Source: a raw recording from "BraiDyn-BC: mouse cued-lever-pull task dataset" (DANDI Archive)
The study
Wide-field calcium imaging of the dorsal cortex in 25 mice trained over 15 sessions to pull a lever after a tone for water, to relate cortex-wide activity to movement and learning. The same mice were also imaged at rest and, after training, under anaesthesia during sensory stimulation.

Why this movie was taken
It is one of the anaesthetised sensory sessions, collected to add sensory-evoked activity to the dataset; the excerpt was not chosen for its content. Female VGluT1-Cre::Ai162 mouse VG1-GC#73, 137 days old, head-fixed, with GCaMP6s in excitatory neurons, imaged through the intact skull (population signal, not single cells). Olfactory bulbs at top, visual cortex at bottom, left hemisphere on the left. Left panel: blue-excited fluorescence, fixed contrast. Right panel: blue minus violet dF/F against each pixel's 25th percentile in this clip, -4.4% (black) to +20.9% (white); brighter = more active, though some blood-flow signal remains on vessels. Clip 0-59.4 s, 199 frames, each averaging 9 raw frames (about 0.3 s), so faster changes are blurred. Stimuli: light flashes to left eye 3.8-4.8 and 42.4-43.4 s; white noise 13.9-14.9 and 51.0-52.0 s; right whisker pad 24.5-25.5 s. Spatial scale not recorded; no behavioural video.

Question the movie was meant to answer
Does cortical activity change with each type of stimulus, where and when, and what happens between stimuli?

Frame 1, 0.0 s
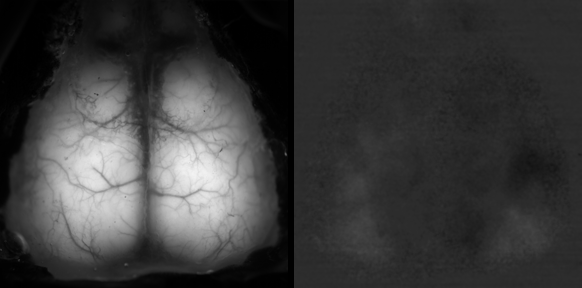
The excitatory neurons of the dorsal cortex are in a quiet moment before any stimulus. GCaMP6s in these VGluT1 cells brightens when spiking and synaptic input raise their calcium, and each pixel sums many cell bodies, dendrites and axons through the skull. Both hemispheres are in view, from frontal motor areas behind the olfactory bulbs, through somatosensory cortex, to visual cortex at the back. The dark midline sinus and branching surface vessels stand out because haemoglobin absorbs the light.

Sensory input reaches each area through thalamus, largely crossed for touch and vision. Left-eye flashes should therefore favour right visual cortex, and right whisker stimulation left barrel cortex; noise should engage auditory cortex on both sides, near the lateral edges of the view. Under anaesthesia, cortex commonly also alternates between silent and active states, so evoked responses must be told apart from spontaneous waves.

Now most of the cortex sits near its own low baseline, consistent with a silent phase. Posterolateral cortex, roughly visual territory, is slightly raised on both sides, while a right lateral patch lies below baseline. No stimulus has occurred, so these differences are probably residual spontaneous activity, its slow calcium decay, or imperfectly corrected blood flow.

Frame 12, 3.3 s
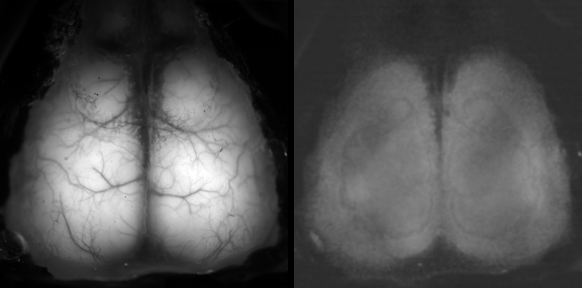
Under anaesthesia, the cortex falls into a deep silent state and then switches almost as a whole into an active one. Both events precede the first light flash, so they are spontaneous. Over the first 2 s, GCaMP6s signal sinks across both hemispheres, faster on the right, probably because firing has stopped and calcium and indicator are decaying. The true trough comes near 2.1 s, so the opening frame was still on the way down rather than settled in silence.

By 2.7 s, excitatory neurons have re-activated in frontal and lateral, probably somatosensory, cortex of both hemispheres. Visual cortex and a right central pocket lag, but by 3.3 s nearly all dorsal cortex is raised. This front-and-side to back order resembles slow waves described in other anaesthetised mice. Recurrent excitation probably spreads the activity, while callosal and thalamic links may couple the hemispheres. With 0.3 s averaging, the exact origin is unresolved. The coming flash will therefore reach an already active cortex.

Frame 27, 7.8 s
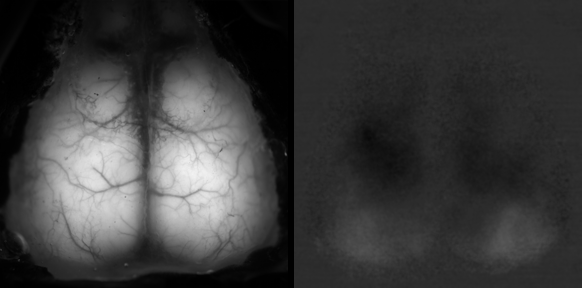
The left-eye flash reaches a cortex already in an active state, and visual cortex then stays active almost alone while the rest goes silent. By 4.2 s, medial and posterior excitatory neurons are still gaining calcium while outer frontolateral cortex is already fading, so part of this rise is the spontaneous wave moving back. The strongest GCaMP6s signal is in right posterolateral cortex, and by 4.8 s it settles into right visual territory, with a weaker counterpart on the left. That bias fits crossed retinal input through the thalamus. The left-side signal could reflect the wave, callosal links or stray light to the other eye.

By 6.0 s the rest of the cortex is back near baseline, yet visual cortex on both sides is still about 12-13% above it. The right side holds level from 5.1 s instead of decaying, and the left climbs from 9% at 5.4 s to 14% at 6.3 s, nearly erasing the right bias, so visual neurons must still be firing within a second of the flash ending. This may be a thalamocortical after-response, or a new active state favouring recently driven cortex; a weaker lateral and frontal rise joins only at 6.3 s. By 7.8 s most areas are quiet, central somatosensory cortex is below baseline, and visual signal lingers. The second flash will test the link.

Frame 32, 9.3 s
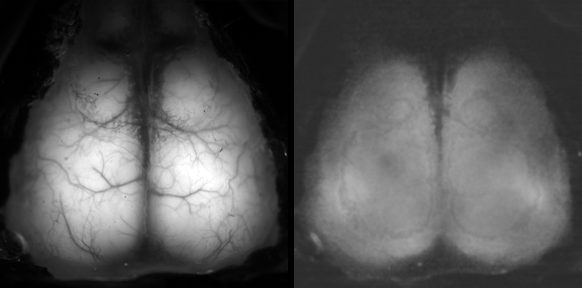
The excitatory network launches another spontaneous cortex-wide active state, more than 3 s after the flash ended and well before the noise. Until 8.1 s, GCaMP6s signal keeps falling centrally and in visual cortex as silence deepens. Then frontolateral cortex ignites almost symmetrically, faint at 8.1 s and clear by 8.4 s, when a separate right parietal-somatosensory patch also rises. By 8.7 s activity has spread through most of both hemispheres, too quickly for a slow blood-flow change to be the main cause.

The front-first order repeats the earlier wave, but the second patch suggests several starting sites or a path through deeper or callosal connections. Lateral pockets join late, the right one last, and posterolateral somatosensory or neighbouring association cortex is strongest at 9.3 s. The most deeply silenced left central area still lags slightly, perhaps through weaker recruitment. Visual cortex has no advantage now, which weakens the idea that new active states simply favour recently driven cortex and makes a flash-linked rebound at 6.3 s somewhat more plausible.

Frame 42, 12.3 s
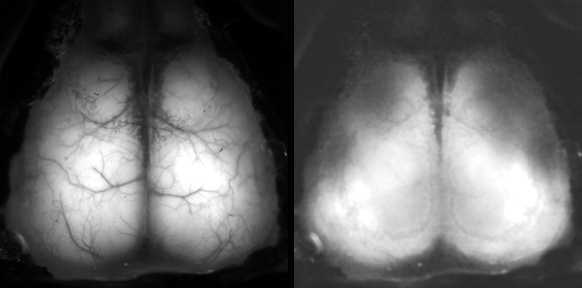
The cortex drops out of one spontaneous active state and builds a stronger one within about 1.5 s, with no stimulus present. By 9.9-10.2 s, excitatory activity concentrates in posterolateral cortex on both sides, strongest on the left, while anterolateral cortex fades. A brief, incomplete lull follows at 10.8 s: the posterolateral foci remain raised, so residual calcium or continued firing carries over.

By 11.4 s, medial and posterior cortex has re-activated on both sides. Anterolateral cortex joins only weakly at 11.7 s and drops back by 12.3 s, while the medial frontal strip and posterior two-thirds keep gaining GCaMP6s signal, saturating the scale in right posterolateral cortex. Anterolateral networks are probably still refractory or ending their active phase early; elsewhere, renewed firing may add to undecayed calcium.

This posterior-weighted second rise recalls the sequence after the flash, but differs from it. Here the whole cortex stays well above baseline through the lull and the posterior two-thirds rise together, whereas at 6.0 s only visual cortex was active. A posterior second phase can therefore arise without a flash, but this one does not reproduce the confined visual activity.

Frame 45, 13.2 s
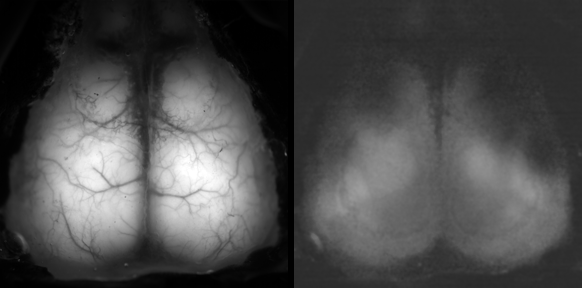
The active state ends across the cortex, and excitatory neurons head back toward silence before the noise starts. The GCaMP6s signal is already falling everywhere by 12.6 s and loses most of its height by 13.2 s, with little sign of a travelling edge. Near-synchronous shutdown is known from other slow-wave recordings, where inhibition, potassium currents and loss of thalamic or callosal drive may contribute. The smooth fade probably reflects calcium and indicator clearing after firing drops, so spiking may have stopped sooner than the signal suggests.

The decline is uneven. Medial visual cortex dims early, while paired parietal-somatosensory patches and posterolateral foci stand out by 12.6 s and remain raised at 13.2 s. These networks may have fired longer or accumulated more calcium. Right anterolateral cortex is already near baseline, consistent with its earlier dropout. The noise at 13.9 s will therefore probably meet a quietening cortex, making a new auditory rise easier to detect if this fade continues.

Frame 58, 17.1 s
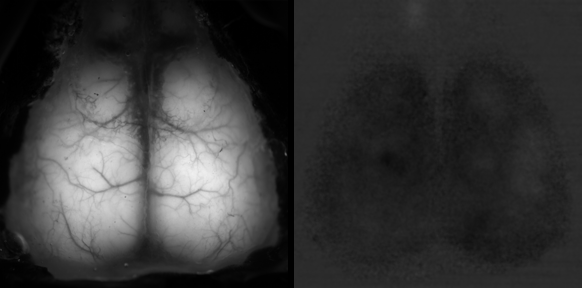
The excitatory network enters another cortex-wide active state, this time starting close to noise onset. At 13.8 s, just before the sound, frontal and right anterolateral cortex is below baseline and only posterolateral cortex keeps residual signal. By 14.4 s, about 0.5 s into the noise, GCaMP6s signal has risen across both hemispheres, most in medial and posterior cortex; frontal and anterolateral areas catch up by 15.0 s, when right parietal-somatosensory cortex is strongest.

In mice under deep isoflurane, sound evokes bursts that reach visual cortex, possibly by spread from auditory cortex (PMC3504086), so the noise may have ended this silence early. However, similarly short lulls ended without any stimulus, so coincidence remains possible. No distinct bilateral auditory focus emerges: the posterolateral edges are raised at 14.4 s but already were beforehand, and auditory cortex is only marginally in view.

Signal fades by 15.9 s, lingers in right lateral cortex at 16.5 s, and falls below baseline nearly everywhere by 17.1 s, deepest in left central and right posterior pockets. The second noise can test the timing.

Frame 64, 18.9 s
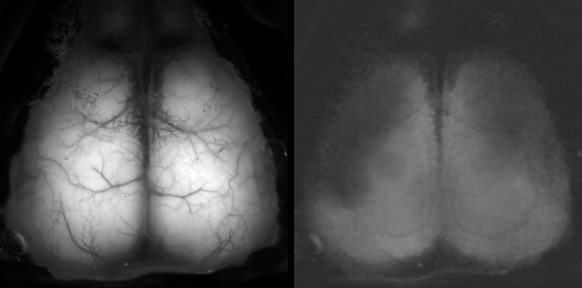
The excitatory network launches another spontaneous active state from deep silence, about 3 s after the noise ended and well before the whisker stimulus. GCaMP6s signal keeps sinking in central and posterior cortex until 17.7 s, even as frontal cortex of both hemispheres and the right lateral edge begin to rise. By 18.0 s frontal and right lateral, probably somatosensory, cortex is clearly active while visual cortex remains silent. Most areas have joined by 18.3 s, with right visual territory among the last.

Anterolateral cortex then fades by 18.9 s, more extensively on the left, where one pocket was barely recruited, as medial and posterior neurons keep gaining calcium. Early starters probably end their active phase first.

This is the third front-first wave from deep silence. The rises at 11.4 and 14.4 s followed incomplete lulls and favoured posterior cortex, so residual excitability may set the route. The noise-period pattern therefore need not be auditory.

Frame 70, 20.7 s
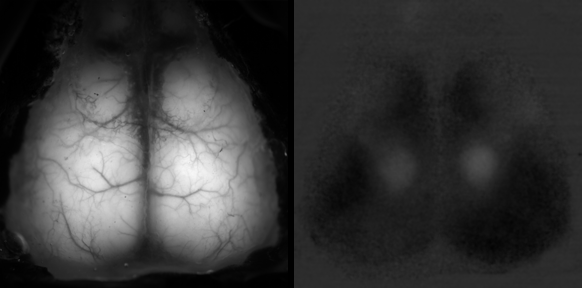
While the active state shuts down, small networks fire on their own. Posterior and lateral GCaMP6s signal is already falling at 19.2-19.5 s when outer frontolateral cortex, which had faded, re-activates on both sides and then declines through 20.1 s. A compact right patch then emerges at 20.1 s and strengthens by 20.4 s, when a weaker mirror-image patch appears on the left. Both brighten while surrounding cortex sinks below baseline, so this is new activity rather than slow calcium decay. By 20.7 s they are fading, as lateral and posterior cortex, especially on the right, deepens into silence.

From their position, the patches are probably hindlimb or trunk somatosensory cortex. The whisker stimulus is still almost 4 s away, so they are not evoked by it. In lightly anaesthetised mice, the corpus callosum helps synchronise such spontaneous activity between hemispheres (PMC5174115). Callosal coupling or shared thalamic drive could link this pair, and an unseen limb twitch could also feed them. Silence here is evidently local enough for frontolateral cortex and one body-map region to escape it.

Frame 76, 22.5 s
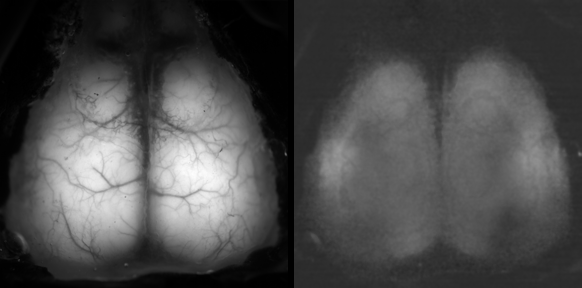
The excitatory network sinks into deep silence, then launches another spontaneous front-and-side-first active state, still 2 s before the whisker stimulus. The paired limb/trunk patches fade in place by 21.3 s without recruiting their neighbours, so that local event did not directly ignite the wave. Their fade over about half a second fits calcium and GCaMP6s clearing after firing stopped.

At 21.6 s, frontal and anterolateral cortex starts to rise on both sides while posterior cortex is still near its darkest. By 21.9 s active neurons form a frontolateral band in each hemisphere, and by 22.2 s signal has climbed across most central cortex. Right posterolateral, probably visual, cortex was the most deeply silenced and still lags at 22.5 s. Lateral somatosensory cortex is strongest on both sides, probably including barrel areas.

This is the fourth such wave from deep silence, strengthening the link between that state and a frontolateral start. Barrel cortex is thus active without whisker input, so a true response must stand out by timing and left-sided bias.

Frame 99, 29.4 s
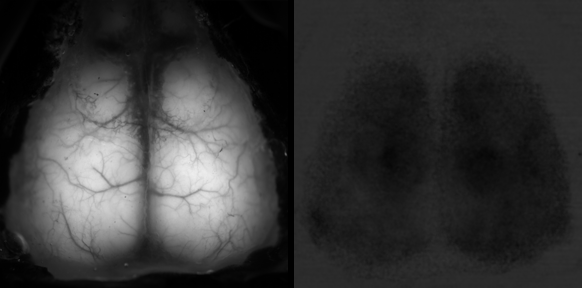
The whisker stimulus arrives as one spontaneous active state is fading, and a stronger cortex-wide state follows within half a second, with no clear left barrel response separating from it. By 23.7-24.0 s excitatory neurons are active across most of both hemispheres, strongest in right posterolateral somatosensory cortex, the wrong side for a right-whisker input; GCaMP6s signal then dips by 24.6 s. At 24.9 s, 0.4 s into stimulation, it rises again everywhere and peaks at 25.2 s. Left lateral cortex gains only slightly more than right (about 7% against 6%), so by 25.8 s the left focus slightly exceeds the right, a possible whisker contribution, but matching oblique bands in both hemispheres fit shared network activity at least as well. The input may have hastened the rise, but shallow lulls also end unaided.

Signal falls nearly to baseline by 26.7 s, then retrosplenial and medial visual cortex lead another state by 27.0 s, without a stimulus. It covers most of the cortex at 27.6 s, with lateral visual territory, lowest on the right, filling in late. By 29.4 s nearly the whole cortex is deeply silent, most of all in paired central pockets, suggesting bilaterally coordinated shutdown.

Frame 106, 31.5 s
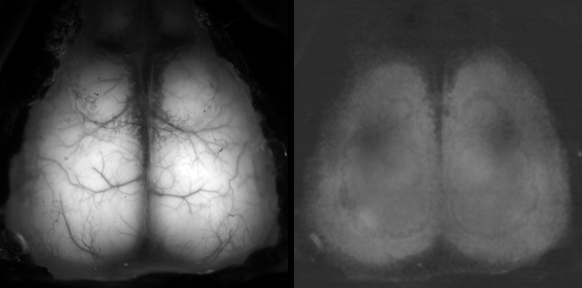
The excitatory network breaks its own pattern, launching a spontaneous active state from deep silence that runs mainly back to front, about 5 s after the whisker stimulus ended. GCaMP6s signal sinks until about 30.3 s, most in central cortex. By 30.6 s, medial visual and probably retrosplenial cortex has risen on both sides, while lateral somatosensory and medial frontal cortex remain silent. Activity then climbs along the midline and spreads outward, reaching medial frontal cortex by 31.2 s and nearly everywhere by 31.5 s. Paired anterolateral pockets, probably somatosensory, join last. Waves from visual towards motor cortex belong to the slow-wave repertoire of other anaesthetised mice (PMC5401891).

Frontolateral cortex was faintly lifting at 30.0 s, so it may have begun to activate without recruiting its neighbours. Posteromedial cortex was somewhat less deeply silenced, and probably recovered its excitability sooner; strong links between retrosplenial, visual and medial frontal areas could carry the wave forward.

I tied deep silence too firmly to a frontolateral start: this wave shows that silence depth alone does not set the route.

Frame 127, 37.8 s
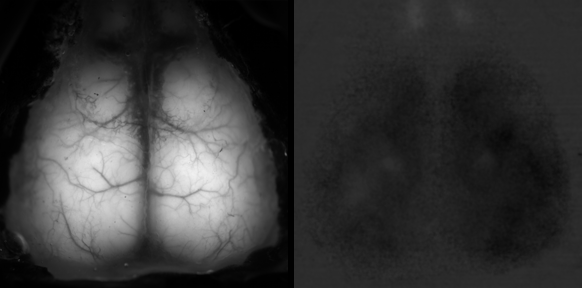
The excitatory network passes through three active phases, separated by incomplete lulls, before the whole cortex falls silent, all without a stimulus. The back-to-front wave includes anterolateral cortex by 31.8 s, but that region is dropping out as medial, posterior and right lateral cortex peaks at 32.4-32.7 s. After a lull at 33.3 s, a second state recruits nearly the whole cortex by 33.9 s and by 34.2 s is strongest in lateral, probably barrel, cortex on both sides. As GCaMP6s signal falls, posterior, especially right visual, cortex goes silent first, so lateral cortex and the paired limb/trunk patches stand out at 34.8-35.4 s. From 35.7 s a third, weaker phase starts in left lateral and frontal cortex and reaches medial and posterior cortex by 36.3 s.

The area that dominates changes from phase to phase, probably because potassium currents and synaptic depression follow each area's own recent firing. The strong lateral activity, 9 s after whisker stimulation ended, further weakens my suggestion of a whisker contribution at 25.8 s.

By 37.8 s nearly all cortex is below baseline, with faint limb/trunk patches persisting. Both olfactory bulbs are slightly raised, perhaps from independent mitral and tufted cell activity or residual blood-flow signal.

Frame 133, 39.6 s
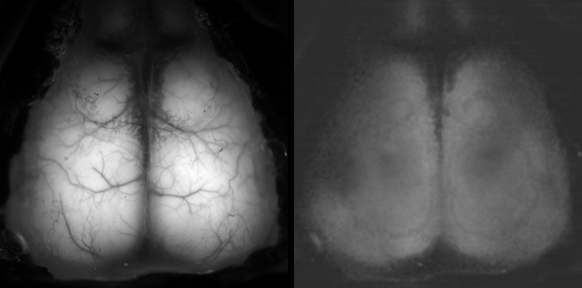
The excitatory network sinks into deep silence, then launches another spontaneous front-and-side-first active state, about 4 s before the next flash. GCaMP6s signal keeps falling in central and posterior cortex until about 38.4 s, when frontal cortex faintly lifts. By 38.7 s both frontal areas are active, with a separate right lateral, probably somatosensory, focus. These join into a frontolateral band by 39.0 s, stronger on the right, while medial cortex rises along the midline. Most areas follow by 39.3 s, right visual territory later than left, and left lateral cortex remains weakly recruited at 39.6 s.

The paired central pockets that stay silent longest match the limb/trunk patches that were still raised at 37.8 s. This supports the idea that networks that fired most recently are the least ready to fire again, probably through potassium currents or synaptic depression, although local inhibition could also hold them back. The olfactory bulb signal stays raised throughout, so it does not follow the cortical cycle.

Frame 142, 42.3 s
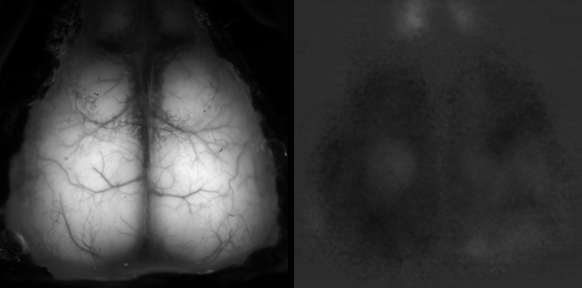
The spontaneous active state peaks and shuts down, and somatosensory networks fire after most of the cortex has quietened. By 40.2 s excitatory activity is strongest in medial frontal and posterolateral cortex, with anterolateral cortex already weak; by 40.8 s GCaMP6s signal is falling widely and the central pockets remain low. Paired limb/trunk patches then brighten from 41.4 to 41.7 s, rising outright rather than merely decaying slowly, so their neurons are firing anew. The right hemisphere joins more broadly: right lateral somatosensory cortex rises by 41.7 s and right visual territory by 42.0 s, while their left counterparts stay low or fade.

The same limb/trunk pair escaped shutdown at 20.4 s and stood out at 34.8 s. Weak participation in the main wave probably leaves these networks rested enough to fire late, though shared thalamic drive remains possible.

By 42.3 s the patches are fading and nearly all cortex is silent, with right visual territory slightly raised but declining. Unlike the first, this flash will therefore meet a quiet cortex, though one with a small right visual excess already present. The olfactory bulbs brighten meanwhile, left more, from independent activity or residual blood-flow signal.

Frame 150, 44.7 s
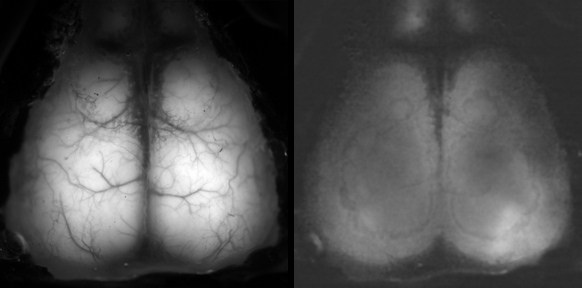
The left-eye flash now drives a clear response in right visual cortex while the rest of the cortex stays silent. At 42.6 s, just after onset, right visual territory is only faintly raised, as it was beforehand. By 42.9 s, half a second after onset, its excitatory neurons are active, about 4% above baseline and 7% above left visual cortex, and they hold this through 43.2 s, with a sharp anterior border against still-darkening somatosensory cortex. This is what crossed retinal input through the thalamus to visual cortex predicts. The absent left response makes stray light an unlikely source of the left signal at 4.8 s; the ongoing wave explains it better.

The response weakens by 43.5 s, as the flash ends, and a faint frontolateral lift subsides again. At 43.8 s right visual and retrosplenial signal turns upward; by 44.1 s left visual and right lateral cortex rise too, with frontal areas slightly later. By 44.4 s nearly all cortex is active, the right limb/trunk area lagging. The posterior lead suggests that evoked activity helped start this state: in other isoflurane-anaesthetised mice, the direction of stimulus-elicited waves depends on the modality (PMC9722264). One spontaneous wave also started posteriorly, so coincidence remains possible. By 44.7 s right visual cortex reaches about 13%, three times the evoked level, so renewed firing probably dominates.

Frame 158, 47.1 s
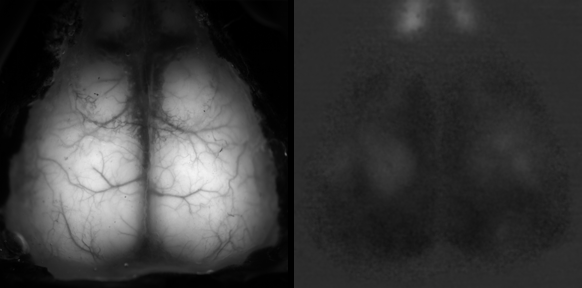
The excitatory network passes activity from visual to somatosensory cortex as this active state runs down. Right visual cortex still dominates at 45.0 s while left posterolateral cortex catches up. By 45.6 s posterior and medial GCaMP6s signal is falling, and paired lateral foci, probably barrel cortex, and round frontal patches, probably motor cortex, stand out. Their joint activity fits known sensorimotor connections.

The limb/trunk pair again fires late. The left patch brightens slightly through 46.2 s against a fading surround, so it was probably still spiking; the weaker right one is already declining. By 47.1 s only traces remain in a silent cortex. The left patch was also slightly stronger at 41.4 s, so a repeatable delay in this network may matter as much as rest.

Both flashes have now been followed by renewed visual firing within a second of their end. The first time it stayed in visual cortex and became bilateral; this time it was right-dominant and merged into a cortex-wide state. A flash-linked late phase is plausible, but two trials cannot establish it. The olfactory bulb signal peaks near 45.9 s, higher on the left, and barely falls as cortex goes silent, so it does not follow the cortical cycle.

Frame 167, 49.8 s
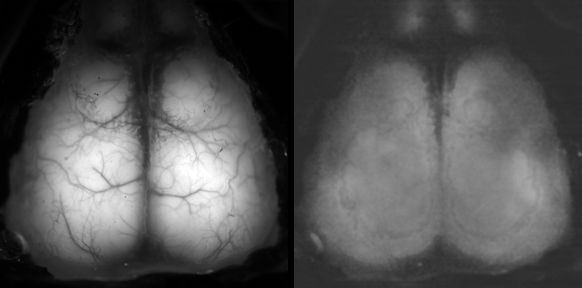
The excitatory network falls to one of its deepest silences, then restarts spontaneously, about 5 s after the flash ended and before the second noise. The left limb/trunk patch fades last, and a faint frontolateral lift on both sides at 47.7 s subsides without recruiting its neighbours. By 48.6 s GCaMP6s signal is lowest in right central and posterior cortex, right frontal cortex is lifting, and a small left focus, probably forelimb somatosensory, stays less dark than its surround. That left focus brightens by 48.9 s as medial and left posterior cortex rise, so activity probably joins from several starting sites. Nearly all cortex follows by 49.2 s.

The right limb/trunk pocket lags most, although its left partner fired longer and more strongly just before. My idea that the most recently active networks are the least ready to fire is therefore too simple, though residual calcium may flatter the left side.

By 49.8 s right posterolateral, probably barrel, cortex is strongest and right anterolateral cortex is weak. Visual cortex no longer favours the right, so the flash's imprint has gone.

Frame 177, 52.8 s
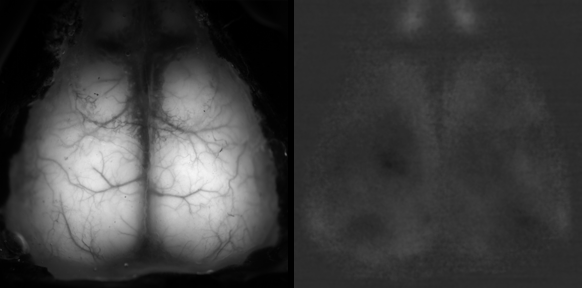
The second noise reaches a cortex that is shutting down, and a brief cortex-wide active state follows, as after the first noise. Retrosplenial and medial visual cortex fade first by 50.4 s, while posterolateral neurons stay active, reversing the more usual anterolateral-first shutdown. GCaMP6s signal is lowest at 51.0 s, about 2% above baseline, with small lateral foci including the probable left forelimb area already visible. At 51.3 s, about 0.3 s into the sound, it is turning upward, most in retrosplenial and medial cortex, and by 51.6-51.9 s both hemispheres are active.

Two noise trials with similar timing, and a similar rise during the whisker stimulus, strengthen the case that sensory input can end a lull. Yet rises this fast follow roughly one or two in ten arbitrary moments in the recording so far, so coincidence remains possible. No distinct bilateral auditory focus appears, so any effect looks global at this resolution.

The state is fading by 52.2 s and nearly all cortex is close to baseline at 52.8 s. A left central pocket, probably limb/trunk, is recruited less than its right partner (about 5% against 8%) and becomes the darkest, so its readiness varies from cycle to cycle.

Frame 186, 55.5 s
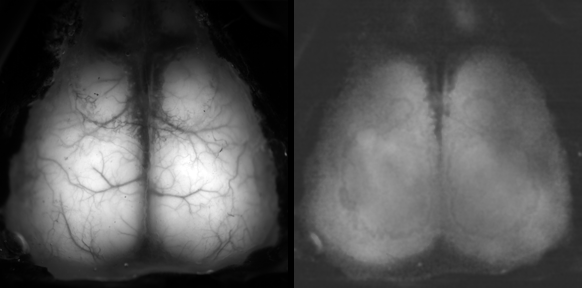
The excitatory network falls to another deep silence, then starts a front-and-side-first active state about 2 s after the noise ended, probably spontaneously. As most areas sink, left lateral somatosensory and left medial frontal cortex briefly brighten at 53.1 s, so part of the left sensorimotor network fires alone. Central and posterior GCaMP6s signal keeps sinking through 53.7 s, even as frontolateral cortex faintly lifts. By 54.0 s, active neurons form a band in each hemisphere, reaching farther back along the right lateral edge. Most cortex follows by 54.6 s, while posterolateral visual patches and a left lateral, probably barrel, pocket lag. By 55.2-55.5 s medial and posterior cortex is strongly active, and frontolateral cortex has passed its peak.

The left lateral pocket that lags had fired alone about 1.5 s earlier, which fits recovery after firing. The left limb/trunk pocket, recruited less than its partner in the preceding state, gains no head start, so rest alone does not make a network fire early; the wave's route and local inhibition probably matter too.

The left olfactory bulb keeps dimming while the right barely changes. The left decline runs through both cortical silence and activity, so slow independent activity, drift or blood flow fits better than inverse coupling to cortex.

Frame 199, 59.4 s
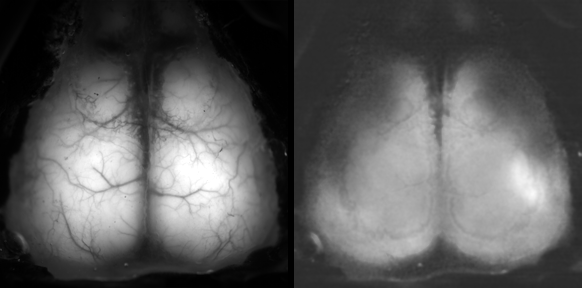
The excitatory network runs two more active states without a stimulus, the second stronger and confined to fewer areas. As the first fades, a right anterolateral patch outlasts its surround at 56.1-56.4 s. By 56.7 s most cortex is near baseline, while an oblique left somatosensory strip, probably limb/trunk, stays raised. This strip brightens again by 57.0 s together with midline cortex, ahead of most areas, and is still prominent when cortex-wide activity returns by 57.6 s. Late firing therefore did not exclude it from starting the next state, though residual calcium may contribute.

After an incomplete lull at 58.2 s, when both lateral edges remain raised, right posterolateral, probably barrel, cortex leads a rebuild by 58.8 s. By 59.4 s it is by far the strongest area; medial and posterior cortex is strong, and frontolateral cortex has dropped out, as at 12.3 s. Such strong right-sided activity without whisker input reinforces a spontaneous reading of the right focus at 23.7-24.9 s.

Across the clip, the second flash gives the clearest localized evoked response, and after the first flash visual cortex alone stayed active. Noise effects remain possible, and whisker effects unresolved, amid spontaneous cycling.

